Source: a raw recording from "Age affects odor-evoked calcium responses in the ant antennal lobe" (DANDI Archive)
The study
The authors image odour-evoked calcium signals in the antennal lobe of living clonal raider ants (Ooceraea biroi) aged about two weeks (nurse-like) or two months (forager-like), asking whether odour coding differs with age. Ants received five general odorants, two alarm pheromones (3% or 48% in paraffin oil) or solvent.

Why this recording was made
It is one trial of that collection, not chosen for its content: a 61-day-old worker given 48% ethanol, a general odorant, triggered from 2.4 to 7.4 s. GCaMP6s is expressed in Orco-positive olfactory sensory neurons and reports calcium in their axons in the glomeruli. Right lobe; up lateral, right anterior. Two-photon, 40 volumes 1.21 s apart, 0-47.18 s; 0.385 µm per pixel. Top: mean of four planes 25-70 µm deep; bottom: four planes 85-130 µm deep; other glomeruli are missed. Left: fluorescence, contrast set separately per row. Right: dF/F against the first three volumes (dark grey none, brighter a rise, black a fall), smoothed. Planes were rigidly aligned in x and y, but depth motion and bleaching are uncorrected; brain movement can produce lobe-wide bright and dark mottling.

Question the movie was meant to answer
Does fluorescence in the lobe change around the ethanol stimulus, where and when, and can any change be distinguished from movement or bleaching?

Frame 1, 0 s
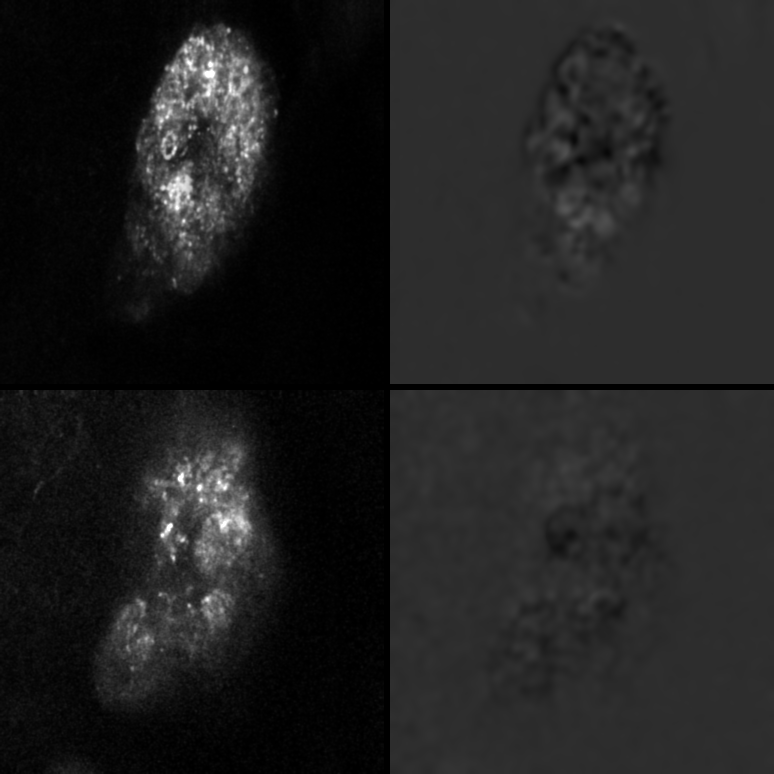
The antennal lobe is at rest, about 2.4 s before the ethanol, so its sensory axons show only baseline calcium. In insects generally, olfactory neurons in the antenna use an odorant receptor paired with Orco as a cation channel. Odour depolarises them, spikes reach their axon terminals, and calcium entering there drives transmitter release onto local and projection neurons. Axons sharing a receptor typically converge on one glomerulus, so an odour's identity is read as which glomeruli become active. GCaMP6s sits only in the Orco-positive axons, so this movie reports the lobe's input, not its output. The trial asks which inputs, if any, ethanol recruits in this old, forager-like worker.

Resting fluorescence already outlines the anatomy: densely packed, speckled axon terminals fill the shallow planes, while the deeper planes separate into rounded glomeruli, including a large one at the medial-posterior end. Brightness here probably reflects axon density and indicator level as well as resting calcium.

The dF/F mottling cannot be an ethanol response. This volume is part of its own baseline, and the fine mix of rises and falls in the shallow lobe, with a weak dark patch deeper, fits slight brain movement better, though spontaneous firing could contribute. It sets the noise any response must exceed.

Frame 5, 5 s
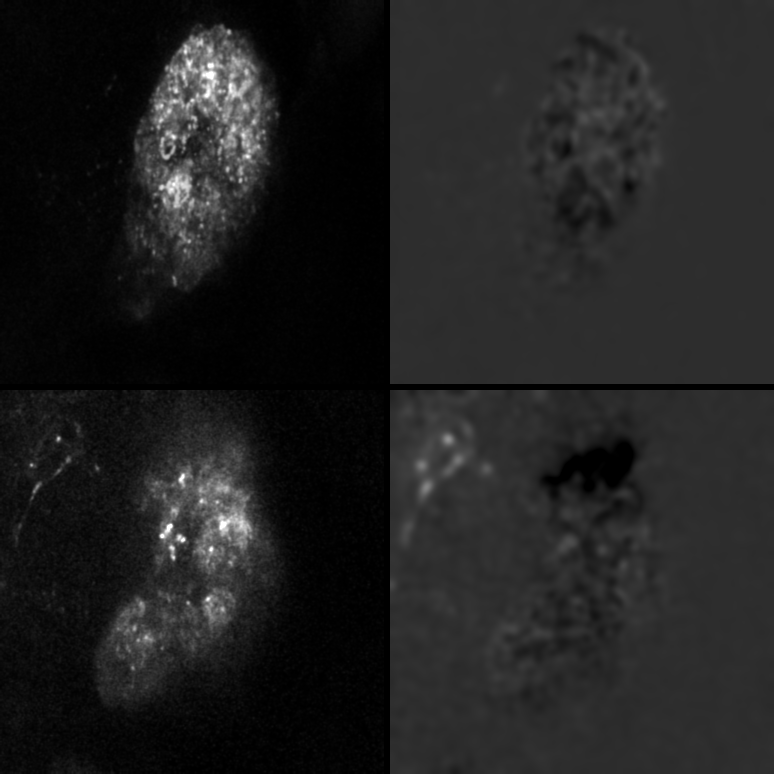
About 2.4 s into the ethanol pulse, beaded, thread-like processes outside the lobe, lateral and posterior to it, light up in one volume, the first sign of a calcium response in this trial. Their signal above the surrounding tissue nearly triples. The main process follows the course of the faint thread already visible at rest, displaced by only about 1.5 µm, so the threads have mostly brightened in place rather than being replaced by other tissue. In a second ethanol trial from this ant, the same beads lit up at the same moment after the pulse began. Calcium entering excited neurites would act this fast and produce beads of this kind. Whether these are stray Orco-positive axons or other cells expressing GCaMP6s is unknown.

Inside the lobe no glomerulus clearly gains calcium. The lateral cluster of axon terminals in the deep planes instead loses about 15% of its fluorescence, and its lateral part blurs. GCaMP6s usually dims more gradually and keeps the terminals' texture, so a small depth displacement is more likely than suppressed firing. The large medial-posterior glomerulus and the shallow lobe stay in place, so this movement is probably local. Whether ethanol provoked it is unknown.

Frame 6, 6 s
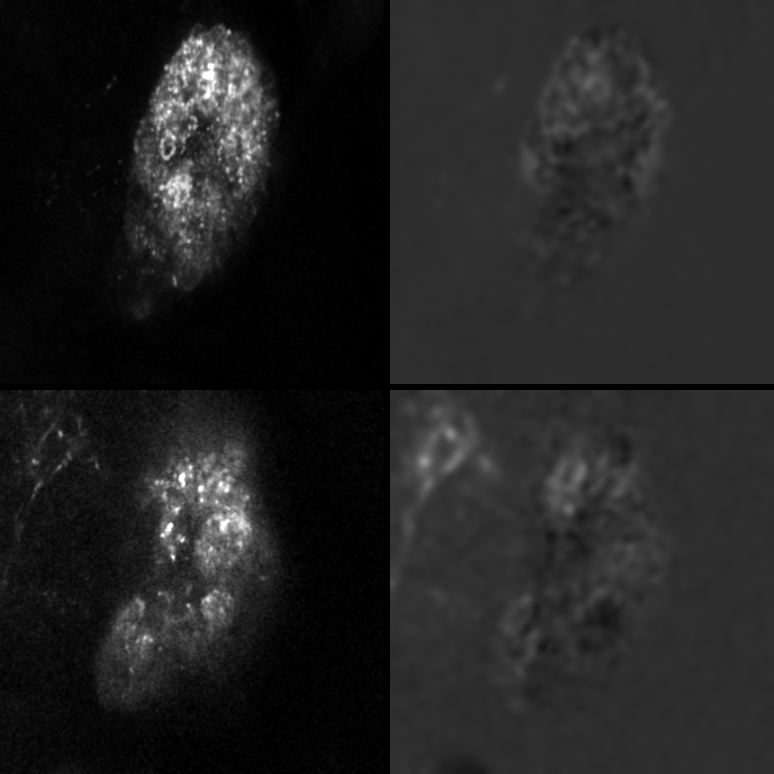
The threads outside the lobe reach about four times their resting signal, and the lateral axon terminals return to the imaged planes. The two therefore behave independently: the terminals' disappearance at 5 s was probably a brief displacement, while the threads keep their outline and go on brightening, as expected if calcium is rising in them. The terminals' speckled texture reappears within one volume, and the round glomerulus next to them regains a sharp outline. Terminals silenced by inhibition would probably have dimmed in place and recovered more gradually.

About 3.6 s into the ethanol pulse, sensory axons in a few small shallow patches also begin to brighten, most clearly along the posterior margin of the lobe, where one patch gains over 30% and a neighbouring one about 14%, against 4% elsewhere. The same places brightened in a second ethanol trial from this ant, which favours a local odour response, although tissue at an edge is sensitive to small shifts. In the deep planes the lateral cluster now sits about 11% above rest, most in its posterior part. That rise lies in tissue that has just moved, so incomplete return in depth could produce it.

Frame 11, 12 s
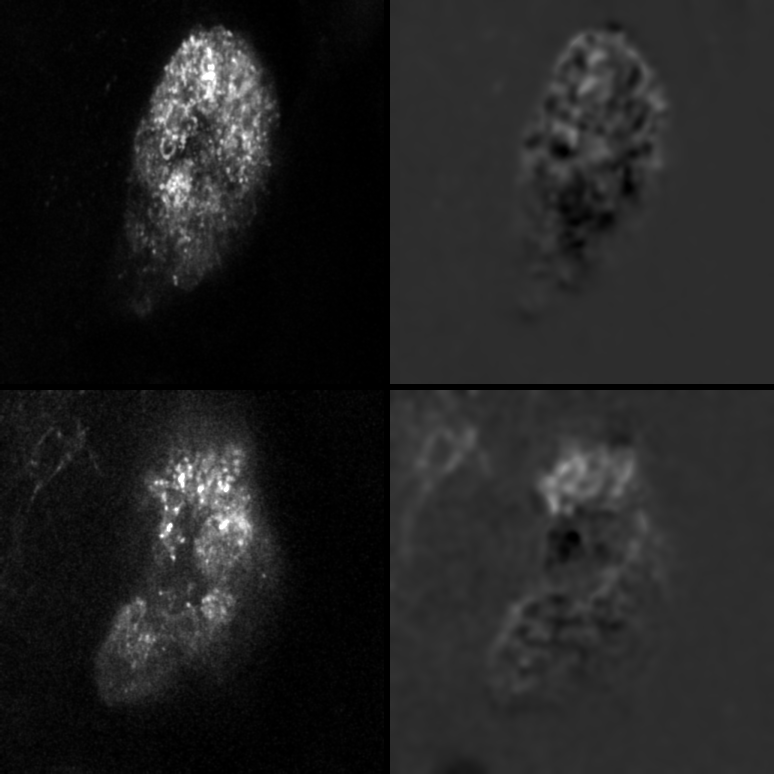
The response to ethanol outlasts the pulse and is now fading where it is easiest to see, in the threads outside the lobe. They hold about four times their resting signal from 6 to 10 s, then lose some 40% of the peak by 12 s. In the shallow lobe, a few lateral and posterior patches of sensory axons reach 25-50% above rest at 7-10 s and remain 15-30% up, while the remaining shallow lobe peaks near 5%. These patches rose in the same places in another ethanol trial from this ant, but not in its trial with the alarm pheromone 4-methyl-3-heptanol, so a sparse glomerular response is probable. Lingering vapour, continued firing and slow GCaMP6s decay could all extend it beyond odour offset.

The deep lateral terminals brighten together too, peaking at 29% near 8 s and still 20% up now, but movement competes with a calcium reading. A neighbouring patch, just medial to the cluster, darkens in the same volume as the rise and stays dark, and the cluster dips at 11 s and recovers at 12 s, as shifting tissue might. The shallow lobe's dark mottling also varies, so not all its change is calcium. Bleaching cannot explain any of the rises. The large medial-posterior glomerulus shows no coherent gain.

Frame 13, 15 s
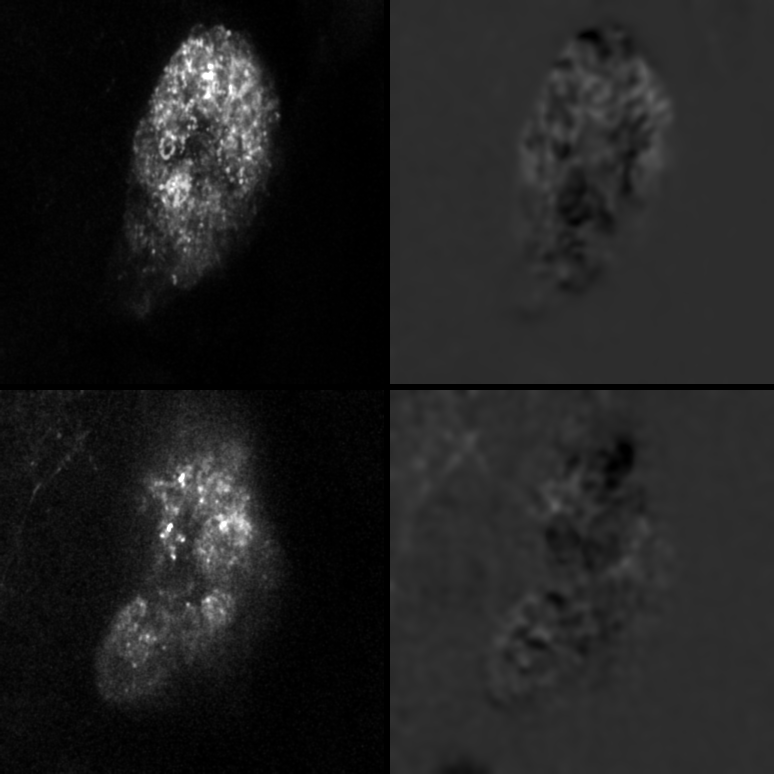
The lateral axon terminals lose their extra GCaMP6s signal within about 2.4 s, going from 20% above rest at 12 s to slightly below it, and depth movement now looks like a major part of why. The anterior terminals lose it first at 13 s, leaving a rise mainly in the posterior part. By 15 s only a weak posterior remnant persists, while the anterior-lateral corner has dropped below baseline and its separate bright puncta have blurred into haze. Decaying calcium would dim terminals toward rest without erasing their texture. The patch medial to the cluster eases only slightly, and the shallow lobe's mottling rearranges in the same volume, as at 5 s.

The threads outside the lobe behave differently. They fade smoothly in place, keeping the same crossing outline, and are still about 1.7 times their resting brightness some 7 s after odour offset. That decline is what clearing calcium and slow indicator decay would give. Shallow patches near the posterior margin remain 5-30% above rest while the rest of the shallow lobe is back to baseline, so a real response is probably still decaying beneath the movement.

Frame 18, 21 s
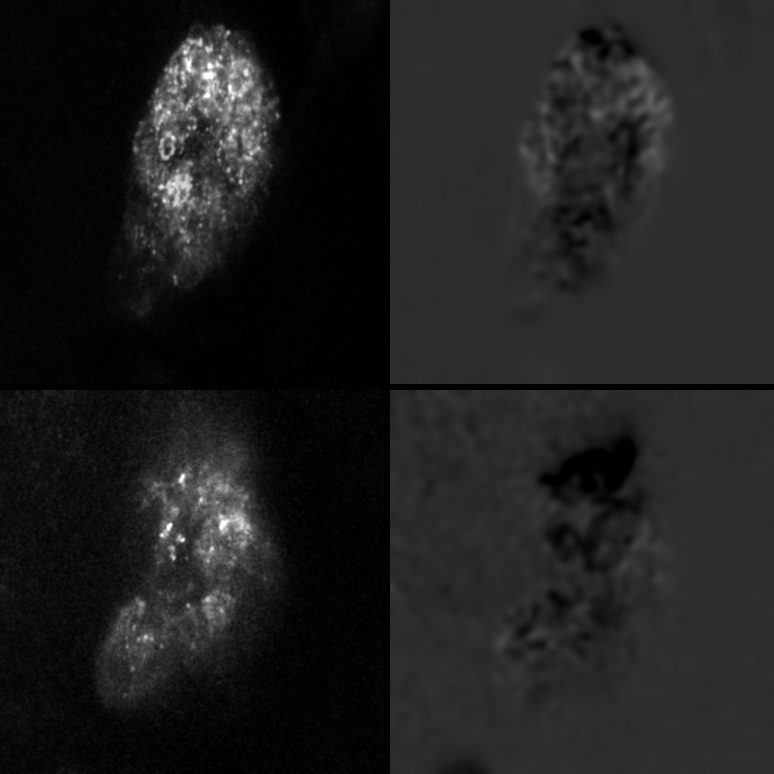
The lateral axon terminals go through a second rise and fall with no ethanol pulse, so tissue movement can produce a large part of the brightening seen at 8 s. Their signal returns at 17 s, reaches about 16% above rest at 18 s, roughly half the earlier peak, and drops below baseline by 19 s. At 21 s the cluster is darker still, some 19% below rest, its bright puncta blurred as at 5 s. Calcium clearance should not take GCaMP6s from above to below rest in one volume or erase the terminals' texture.

As at 8-12 s, the patch medial to the cluster darkens most when the cluster is bright, and the shallow lobe's dark mottling deepens and eases with it. This recurring pattern suggests the lobe is shifting repeatedly in depth. Lateral inhibition between glomeruli or spontaneous firing could contribute, but would not blur the terminals.

The threads outside the lobe do not join this second cycle. They reach their resting level by about 16 s and keep dimming, and most of the posterior shallow signal stays near rest. Their earlier rise therefore does not simply follow the deep cluster's motion, which supports a calcium response to ethanol there. The large medial-posterior glomerulus again shows no coherent rise.

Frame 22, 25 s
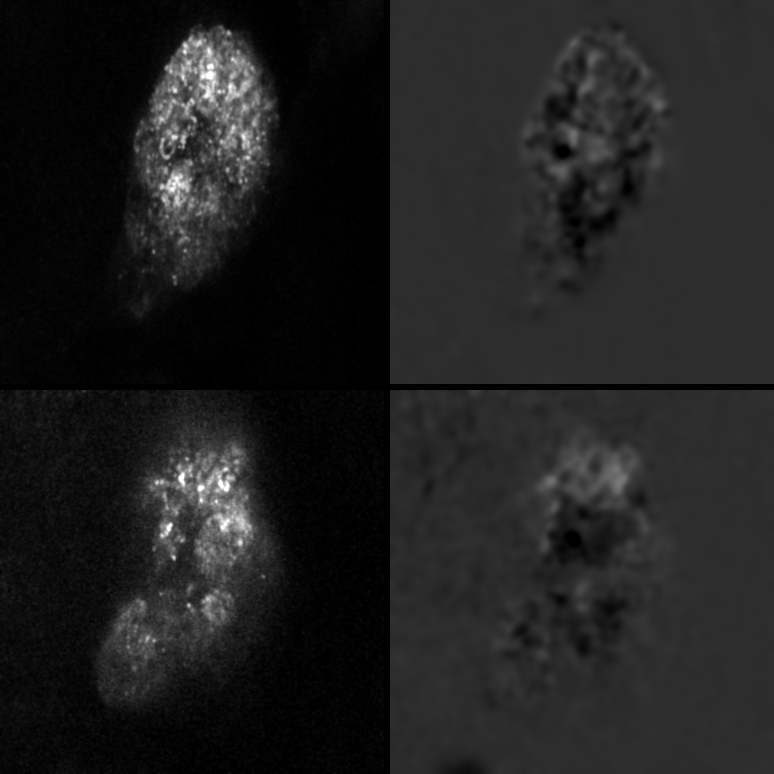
The lateral axon terminals return to the imaged depth and brighten again about 18 s after ethanol offset, so this rise is more likely tissue movement than a delayed odour response. They go from far below rest at 21 s to slightly above it at 22 s, dip below it again at 23 s, then recover to about 11% above rest by 25 s, with their bright puncta restored. GCaMP6s in steadily calcium-loaded terminals should not reverse this way from volume to volume, although spontaneous firing could add to the last rise.

The shallow lobe changes too: its lateral tip loses its dark patch after 21 s, and a dark spot deepens beside a ring-shaped axonal structure that itself stays sharp. The patch medial to the cluster stays dark even during the 23 s dip, so the opposition described at 21 s is imperfect. Muscle, gut or haemolymph pumping may be shifting the brain irregularly, but none of these is imaged. The threads outside the lobe, which brightened during ethanol, stay dark, and the large medial-posterior glomerulus still shows no coherent gain.

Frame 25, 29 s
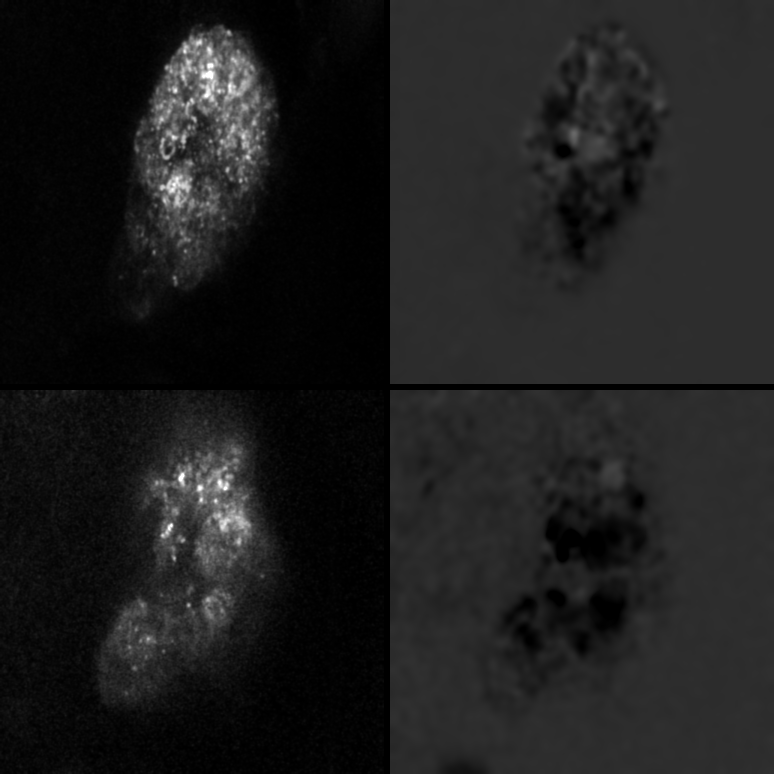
The deep glomeruli lose GCaMP6s signal together in one volume, about 22 s after ethanol offset, which fits another small brain shift better than odour-specific calcium. The lateral axon terminals weaken at 27 s and brighten again at 28 s, most strongly in the anterior part. By 29 s they fall close to rest, leaving only a small anterior remnant.

At the same time the dark patch medial to the cluster widens toward the anterior, and the small medial glomerulus and the lateral part of the large medial-posterior one drop too. This breaks the opposition described at 21 s, so the movement probably has no single repeating direction. Unlike at 5 and 21 s, the lateral puncta remain visible, so a brief shared drop in firing cannot be excluded, though GCaMP6s usually decays more slowly. The shallow lobe keeps nearly the same mottling, so any shift is probably uneven with depth. Slow bleaching may lower the baseline but cannot explain the one-volume fall.

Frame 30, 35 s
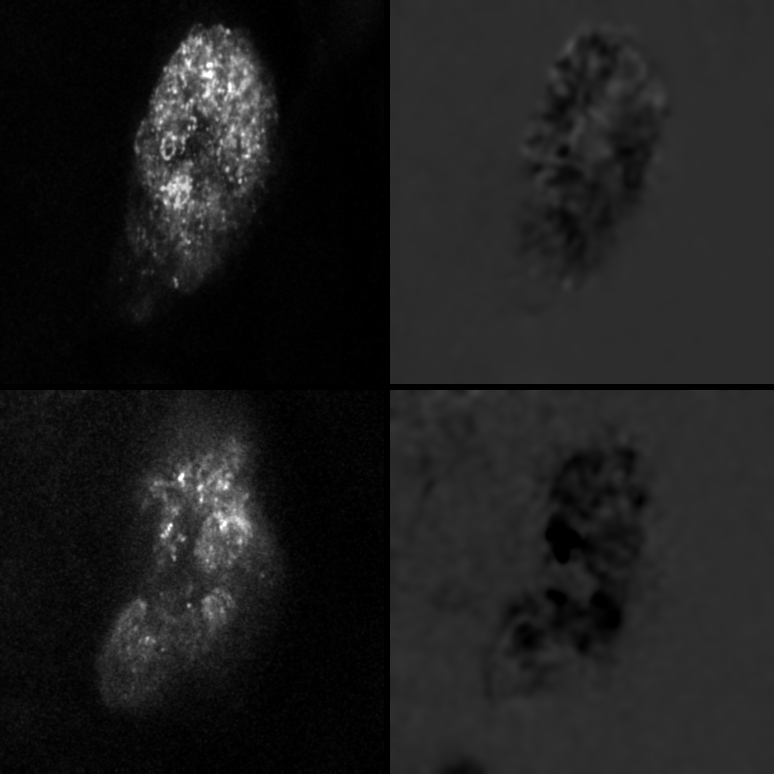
The lateral axon terminals repeat their rise and fall about 23 s after ethanol offset, strengthening the case that small brain shifts, rather than odour-driven calcium, dominate this signal. They jump from near rest at 29 s to clearly above it at 30 s, weaken at 31 s and are mostly below baseline by 33 s. A small anterior remnant at 34 s is gone at 35 s. The one-volume rebound also makes the shared firing drop I allowed at 29 s less likely.

By 35 s the anatomy itself has changed: the lateral puncta soften, the small medial glomerulus turns from a ring into a cap, and the large medial-posterior one narrows laterally. Calcium changes alone should not redraw these outlines, so another depth of tissue has probably entered the planes. The shallow mottling becomes more diffuse too.

The deficits medial to the cluster and in the medial glomeruli persist throughout, perhaps reflecting a lasting offset plus bleaching. Spontaneous firing could still contribute to the 30 s rise.

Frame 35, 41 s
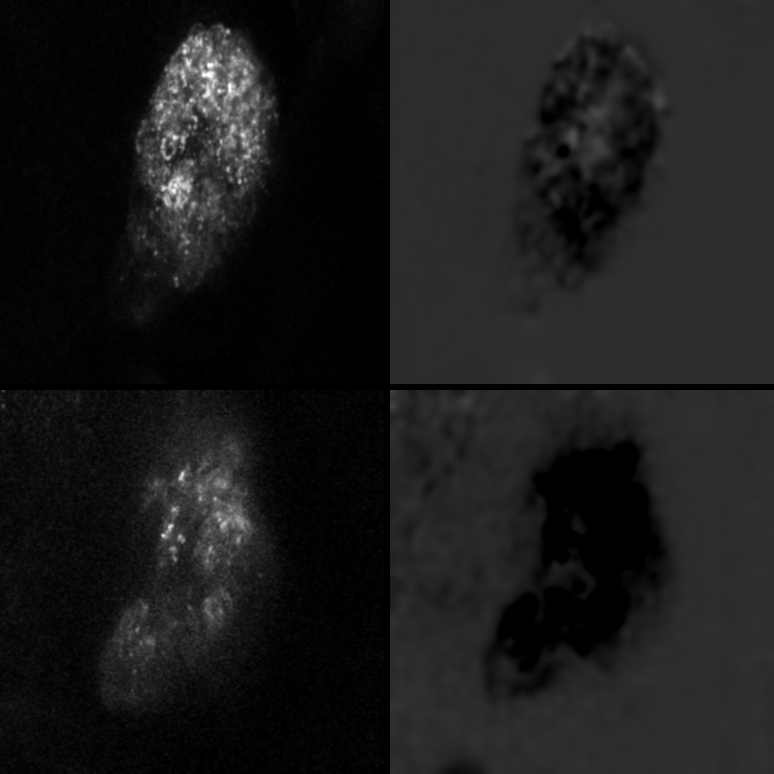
The deep part of the lobe probably undergoes its widest displacement yet, about 34 s after ethanol offset, and nearly all its glomeruli lose 30-40% of their GCaMP6s signal within one volume. The lateral axon terminals first repeat their cycle: they edge just above baseline at 36 s, fade through 38 s to below rest at 39 s and rebound at 40 s. At 41 s they collapse far below rest and lose most of their bright puncta, while the large round glomerulus beside them and the large medial-posterior one dim too.

A column of puncta on the posterior side keeps its brightness, and part of the patch medial to the cluster, dark for many volumes, is relieved. The small medial glomerulus looks like a ring again. A shared fall in firing or bleaching would not spare one group of terminals or redraw others. The glomeruli hardly move sideways, by 1 µm or less, so the shift is probably in depth, and strongest in the deep tissue, since the shallow lobe keeps its texture with only shifting mottling. The late rises of the lateral terminals are now only 3-4% above their starting level, far below the 29% reached just after ethanol, so they show that movement affects this cluster without accounting for all of that earlier brightening.

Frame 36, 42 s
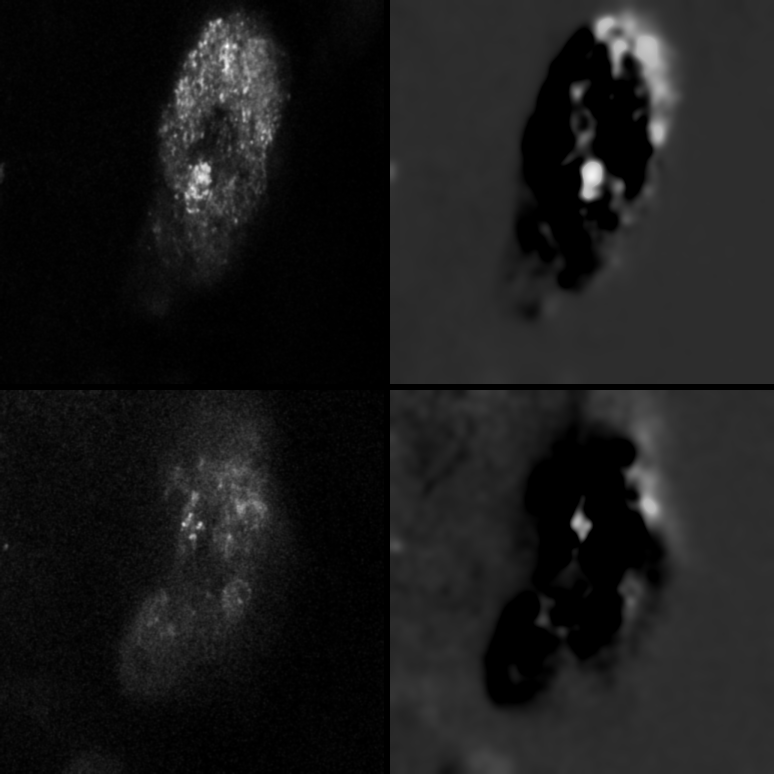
The whole antennal lobe lurches toward the anterior and slightly lateral in one volume, about 35 s after ethanol offset, in the clearest movement of the trial. In both depth ranges, the glomeruli shift together: the brightest shallow one, the deep puncta column, the small medial ring and the large medial-posterior glomerulus keep roughly their relative positions. The dF/F rises lie along the lobe's leading anterior-lateral edge and where the bright shallow glomerulus has arrived, while most of the rest falls below baseline. Sensory axons changing their calcium would not relocate.

Depth or shape has changed too: the shallow ring of axons disappears, its dark neighbouring core widens, and some puncta stretch, perhaps because planes caught different moments of the movement. The 41 s note described motion as strongest at depth, but this one involves the shallow lobe equally. Muscle contraction or struggling probably moved the brain. The compact bright glomerulus could also carry extra calcium, but this volume cannot show that.

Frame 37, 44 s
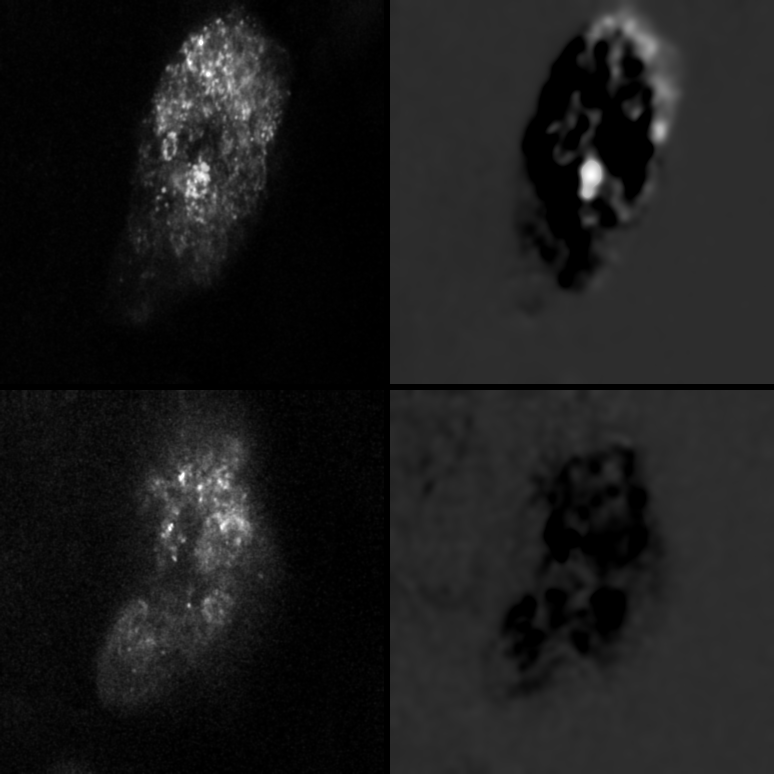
The deep antennal lobe swings back toward the posterior in one volume, about 36 s after ethanol offset, while the shallow lobe returns only in part. The lateral puncta, the small medial ring and the large medial-posterior glomerulus shift together and sharpen. At the same time, the rise along the deep leading edge vanishes and the broad deficit shrinks to patches, so most of the change at 42 s came from displacement rather than calcium. The remaining deficits in the lateral cluster and medial glomeruli probably combine a leftover depth offset with bleaching.

In the shallow lobe the axonal ring reappears and the posterior side swings back, but the compact bright glomerulus and the anterior-lateral rim stay where the lurch left them, still above baseline. The tissue is probably recoiling unevenly, or the planes caught different moments of the return. Extra calcium in that glomerulus remains possible, but its position has not recovered, so this volume cannot test it.

